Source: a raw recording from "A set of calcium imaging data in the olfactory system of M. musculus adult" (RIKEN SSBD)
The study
Two-photon GCaMP imaging in living adult mice, at several stages from olfactory sensory neurons to mitral/tufted cells, comparing activity during nasal airflow with activity during odors at several dilutions.

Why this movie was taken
It is one trial of many, not chosen for what it shows; the same series includes trials with increased nasal airflow. It films olfactory bulb glomeruli (mitral/tufted cell dendrites, inferred). GCaMP brightens when calcium rises; its variant and the mouse genotype are not recorded. Odor: benzaldehyde 1:2000 (inferred from a file label). Artificial sniffing, one cycle per 0.6 s (inferred). Stimulus times are not recorded; onset near 43 s is inferred from sampled trials of this series, and the end is unknown. Both panels show the same 485 x 24 µm strip, 0.66 µm per pixel, enlarged 3x. Top: fluorescence, fixed contrast, lightly smoothed. Bottom: dF/F against the mean of 36-41 s, 4 µm blur: black no change, red +30%, yellow +80%, white +150% or more, blue -25%, cyan -50%. There are 267 frames, 0.105 s apart, each the mean of 3 scans, covering 36.0-63.9 s of a 70 s recording. Detector offset was not subtracted; motion and bleaching were not corrected.

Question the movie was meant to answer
Does fluorescence in the strip change during the trial, and if so where, when, and with any relation to the sniff cycle?

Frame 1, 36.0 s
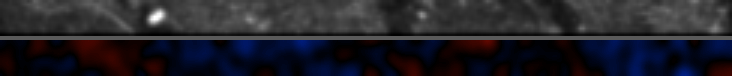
The strip crosses several olfactory bulb glomeruli, where the nose's signal reaches the brain. Axons of sensory neurons expressing the same odorant receptor converge on one glomerulus and release glutamate onto the tufted dendrites of its mitral and tufted cells, while local interneurons inhibit both sides of the synapse. GCaMP, here probably in the mitral/tufted dendrites, reports the calcium that enters as they depolarise and fire. From other work, many sensory neurons also respond to the pressure of airflow, so each sniff can drive glomeruli without odor. Artificial sniffing fixes that rhythm, and the trial asks how benzaldehyde changes activity already paced by air.

The glomeruli are now in their pre-odor state. Their neuropil glows dimly and fairly evenly, broken by dark gaps that are probably blood vessels or borders between glomeruli. One compact, very bright body beside such a gap may be a cell body or a thick process, and the thin line near it is probably a dendrite.

Calcium sits near baseline, with only weak departures. Neighbouring patches lean the same way, slightly up in one stretch and slightly down in others, which could be airflow-driven activity caught at one sniff phase, or just noise; one frame cannot separate them.

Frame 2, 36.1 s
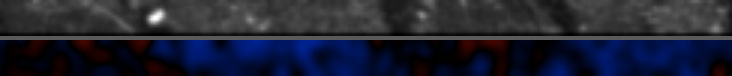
The glomerular neuropil dips slightly in calcium over two broad stretches: one between the bright body and the first dark gap, the other beyond the second gap. Both now sit a little below their 36-41 s average, while the tissue between the gaps and at the end on the far side of the bright body stays mixed around baseline, and the small rise seen there has mostly faded. Because the reference averages over several sniffs, a value below it need not mean inhibition; it could simply be the trough between two airflow-driven inputs, when mitral/tufted dendrites receive less glutamate and clear calcium.

The step lasts about a sixth of a sniff cycle, so that timing is possible, and agreement across whole stretches makes independent pixel noise a weaker explanation. Slight tissue movement could also dim them together, and only a return at 0.6 s intervals would support a sniff rhythm.

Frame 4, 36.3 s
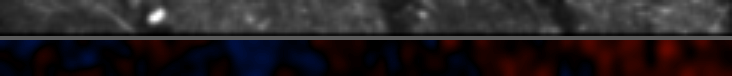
The mitral/tufted dendrites beyond the second gap are probably receiving their next airflow-driven input. Their calcium stayed low until 36.2 s, then within one frame rose slightly above the pre-odor average across the whole stretch, spreading into the near part of the tissue between the gaps. A step that quick suits calcium entering as sensory axons release glutamate, since GCaMP usually brightens faster than it decays.

The stretch between the bright body and the first gap recovers less: its edges return to baseline while its middle stays slightly low. Tissue on the far side of the bright body remains mixed. From other work, glomeruli differ in airflow sensitivity and in when they fire within a sniff, so separate glomeruli could produce this unevenness.

The rebound favours the sniff trough over lasting inhibition for the earlier dip. The bright body and thin process hold their positions, so sideways movement is unlikely, though a small focus shift is not excluded. One swing does not establish a 0.6 s rhythm.

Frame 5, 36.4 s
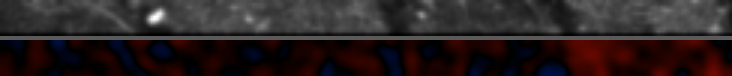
The mitral/tufted dendrites beyond the second gap keep gaining calcium for a second frame, reaching roughly 10% above the pre-odor average. The rise now fills the stretch more evenly, including neuropil right beside the gap that was still near baseline at 36.3 s. Continued glutamate release from airflow-driven sensory axons, plus GCaMP's own lag, would give such a climb over about 0.2 s, and two consecutive increases make noise less likely.

The tissue between the gaps has slipped back to a mix around baseline, so the spread into it that I noted at 36.3 s was probably a brief fluctuation. The rise now stops sharply at the gap, as expected if a glomerular border there separates dendrites fed by different receptor types. A uniform focus shift fits this less well.

Between the bright body and the first gap, the low middle has returned to about baseline, possibly a weaker or later input. Whether this repeats each sniff is still untested.

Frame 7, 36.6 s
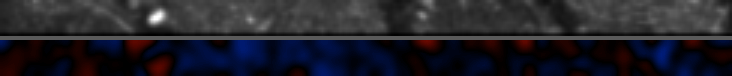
The mitral/tufted dendrites beyond the second gap lose the small calcium gain they had just made. The rise thins into patches at 36.5 s and by 36.6 s the stretch is mixed around its pre-odor average, slightly low toward its far part. If the rise was an airflow-driven input, this is its end: glutamate release wanes, perhaps helped by local inhibition, and the dendrites clear calcium. Falling within about 0.2 s is quick for many GCaMP variants, so some focus shift or noise may contribute.

Between the bright body and the first gap, the neuropil falls together below average for the second time, about 0.5 s after its low at 36.1 s. It is still falling, so the next trough has yet to come and a 0.6 s sniff remains possible. The signal beside the bright body now rises along one edge, which hints at slight tissue movement, so I trust my earlier stability argument less. The rhythm remains unproven.

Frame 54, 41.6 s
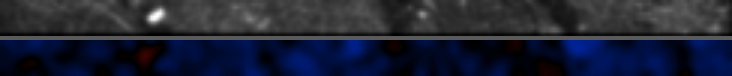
The glomeruli stay in their airflow-paced, pre-odor state, and the sniff rhythm is now clear. In the dendrites between the bright body and the first gap, and in those beyond the second gap, calcium rises and falls about every 0.60 s through the whole interval, by roughly 8% either side of the average. The two stretches crest within about 0.01 s of each other. The current low is one trough: both were low at 40.9 s, rose to about 5-8% above average at 41.1-41.2 s, then sank by 41.6 s.

Repetition at the sniff period suits sensory axons releasing glutamate with each inhalation, dendrites depolarising, then input waning and calcium clearing. Sniff-coupled bulb activity is thought to be driven by nasal airflow [PMC3610170]. Tissue between the gaps swings only about 2-3% and that beyond the bright body about 1%, so those glomeruli look poorly airflow-sensitive. In another trial of this field, increased airflow strongly excited the same two stretches and hardly touched the tissue beyond the bright body. That patchiness makes a uniform focus shift at breathing pace unlikely. Calcium has built up nowhere; the slight dimming elsewhere may be bleaching or drift.

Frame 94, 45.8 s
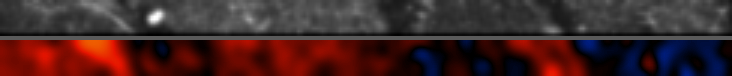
The glomeruli have entered their odor response, at a time that fits the inferred benzaldehyde onset near 43 s. Mitral/tufted dendrites on the far side of the bright body, which barely followed airflow, fire a burst: their calcium starts up at 43.5 s and reaches about 140% above the pre-odor average at 43.9 s. The branching processes that brighten there are the active dendrites themselves. Calcium then falls to about 70% by 44.6 s and swings between roughly 35 and 55% with each sniff by 45.3-45.8 s. So steep a decline under repeated sniffs suggests fast adaptation; in rodents, sensory neurons adapt in the nose [PMC4585128].

As the burst starts, the two airflow-driven stretches pause. Beyond the second gap the sniff crest due near 43.7 s is missing, and beside the bright body it is weak and stays below average. Inhibition of their input or a brief interruption of flow at the odor valve could explain this.

Both resume by 44.3 s. Dendrites beside the bright body then climb with each sniff, to about 17, 25 and 35%, as odor input builds. Beyond the second gap they only cycle around baseline. The process along the second gap brightens by about 15-25% from 43.6 s, as the burst begins; its odor timing suggests calcium, though a focus change is possible.

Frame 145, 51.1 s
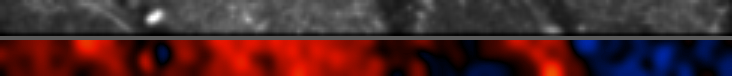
The odor response has shifted between glomeruli. Mitral/tufted dendrites between the bright body and the first gap now carry the stronger signal: sniff-paced crests built from about 40% above the pre-odor average near 46 s to about 50% at 49.1 and 50.4 s, with a trough near 20% at 50.7 s. Growing odor input, or calcium carried over from sniff to sniff, could build this plateau; glutamate release onto these dendrites can facilitate over successive odor inhalations in some glomeruli and adapt in others [PMC8059884]. Dendrites beyond the bright body have declined from crests near 60% to about 30-50%, with troughs near 20%, and they now cycle clearly with each sniff, as adapting input would produce.

Beyond the second gap, dendrites still cycle, but from about 12% below average at 50.6 s to just above baseline at 50.9 s. The dendrites beside the bright body now crest about 0.1 s after them, although before the odor the two cycled in step. Those beyond the second gap hold roughly their old place in the sniff, so the odor has delayed the others, as a later odor-driven input added to the airflow-driven one could do. The lowered range beyond the second gap could mean inhibition, but bleaching or focus drift is equally plausible. The process along the second gap stays about 20-35% up with little cycling, unlike the neuropil.

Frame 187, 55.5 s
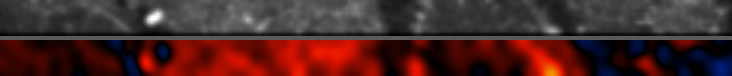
The odor response persists but is a little smaller, and sniff-paced input stays strong. Mitral/tufted dendrites between the bright body and the first gap have sunk since about 52 s to roughly 14% above the pre-odor average in troughs, below their 20% trough at 50.7 s. They still reach about 40% at 55.1-55.2 s before slipping to about 27%. Each burst of glutamate thus still drives them, while less calcium persisted between most sniffs, so the plateau has not kept growing. Mild sensory adaptation or inhibition could explain this.

Beyond the bright body, dendrites have faded further, from sniff crests of about 35% at 51.4 s to 28% at 54.6 s, and at 55.5 s hold only about 8% and barely cycle.

Beyond the second gap, dendrites rise to baseline at 55.0-55.1 s, fall by 55.2 s and start rising again at 55.5 s while the other stretch is still near its low. The roughly 0.1 s delay beside the bright body therefore holds sniff after sniff for as long as the odor response lasts here. Their lowered range could still be bleaching or drift. The process along the second gap has crept up to about 35%. The measured sideways shift of a micrometre or so does not reproduce that gain, so slow calcium or a focus change is likelier.

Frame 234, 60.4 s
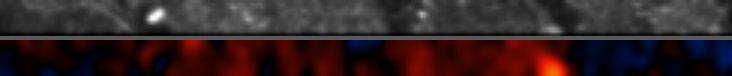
The odor response has collapsed, leaving the glomeruli close to their airflow-paced state. Mitral/tufted dendrites between the bright body and the first gap still crested near 40% above the pre-odor average at 55.7 s; the next crests reach only about 20%, and the trough at 56.6 s is down to 4%. By 59.9 s they crest at 18% and clear to about baseline by 60.3 s before rising again. Losing plateau and crest height within about two sniffs, after twelve seconds of strong response, suggests benzaldehyde stopped near 56 s; gradual adaptation would be slower. Responses to increased airflow, in another trial of this field, also collapse then. Dendrites beyond the bright body fade more smoothly to near baseline by about 57-58 s.

Beyond the second gap, dendrites still cycle and still lead, by a little under 0.1 s, so the shift in timing outlives most of the odor-driven calcium. Their range stays below average even as the odor response fades, so bleaching or drift now looks likelier than the odor-driven inhibition I suggested. Tissue between the gaps stepped up to about 10-15% within a frame near 55.5 s and stays there with little cycling; the altered puncta and gap edge beside it favour displacement. The process along the second gap peaks near 40% around 57.5 s and has only begun to fade.

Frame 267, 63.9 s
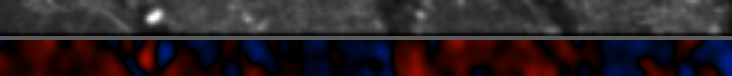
The glomeruli have probably returned to airflow-paced activity, with little odor response left. Mitral/tufted dendrites between the bright body and the first gap rise from slightly below the pre-odor average at 63.2-63.3 s to about 10% above at 63.5-63.6 s, then sink below it by 63.8 s. That is close to their pre-odor swing, so each sniff still triggers glutamate release but calcium no longer accumulates between sniffs. Odor having ended fits best.

Beyond the second gap, dendrites crest slightly earlier, at 63.4 s, and start recovering at 63.9 s while the other stretch stays low. Their lead has narrowed to about 0.05 s, half of what it was during the response, so the two stretches are coming back into step. Their crest now exceeds baseline, which weakens bleaching as the cause of their earlier lowered range; focus drift or fading inhibition fits better.

Tissue between the gaps stays raised without clear cycling. Paired gain and loss on opposite sides of the bright body shows displacement, so that elevation remains doubtful as calcium. The process along the second gap has faded to about 10% although the tissue has not moved back, which separates its slow signal from sideways displacement.

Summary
Sensory axons release glutamate onto mitral/tufted dendrites in each glomerulus, and GCaMP reports the calcium that follows. From 36 s to about 43.4 s, two glomerular stretches, one between the bright body and first gap, the other beyond the second gap, rose and fell together by about 8% either side of average every 0.60 s, probably driven by airflow. At 43.5-43.9 s the dendrites beyond the bright body, almost silent until then, jumped to about 140% above baseline, while the two airflow-driven stretches missed or nearly missed one sniff. The burst fell to about 70% within a second, then declined with sniff-paced ripples to near baseline by about 57 s. Beside the bright body, sniff-paced calcium built up more slowly, to crests near 50% at 49-50.4 s, and still reached 40% at 55.7 s. It then collapsed within about two sniffs, which suggests the odor ended near 56 s. Beyond the second gap, dendrites only cycled, within a slightly lowered range. Airflow-paced activity remained at 63.9 s.

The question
Yes. Fluorescence changes in three stretches, with clear relations to the sniff cycle. Beyond the bright body it bursts at 43.5 s and adapts; beside the bright body it builds from about 44.3 s and ends near 56 s; beyond the second gap it follows sniffs throughout with no net rise. All three share a 0.60 s period while active. Before the odor the two airflow-driven stretches crest within about 0.01 s of each other; during it, those beside the bright body crest about 0.1 s later. In the increased-airflow trial of this field, the same two stretches rise by 80-110% and stay nearly in step, while the tissue beyond the bright body gains under 10% at onset. That separates odor from airflow responses here. Without a recorded sniff signal, absolute phase cannot be assigned. Single trials, unrecorded stimulus times and uncorrected movement of about 1.3 µm limit attribution to benzaldehyde, and the rise between the gaps after 55.5 s is probably displacement. The process along the second gap brightens by 15-40% from odor onset, more than displacement explains; calcium or a focus change could cause it.

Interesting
First, odor seems to shift one glomerulus within the sniff. Dendrites beside the bright body slip from in step to about 0.1 s late during the response, and the delay shrinks to about 0.05 s by the end, while those beyond the second gap roughly keep their place. An airflow-driven input joined by a later odor-driven one would do this, so timing could mark odor in glomeruli that also sense air. I am fairly sure of the shift, not its cause; averaging trials by recorded sniff phase, across dilutions and airflow rates, would test it.

Second, neighbouring glomeruli adapt differently: dendrites beyond the bright body peak within about 0.4 s and decay, while those beside them build and hold for over ten seconds. Glutamate input itself can adapt or facilitate differently between glomeruli [PMC8059884], so sensory input could explain it. I am fairly sure of the difference, not its cause; imaging axons and dendrites together would test it.

Third, both airflow-driven stretches falter for one sniff exactly as the burst begins, and no such gap appears at the onset of increased airflow. Inhibition from the newly active glomerulus, odor suppressing their input, or flow interrupted by the odor valve could each do it. My confidence in the cause is low; recording nasal pressure and switching the valve to clean air would separate them.

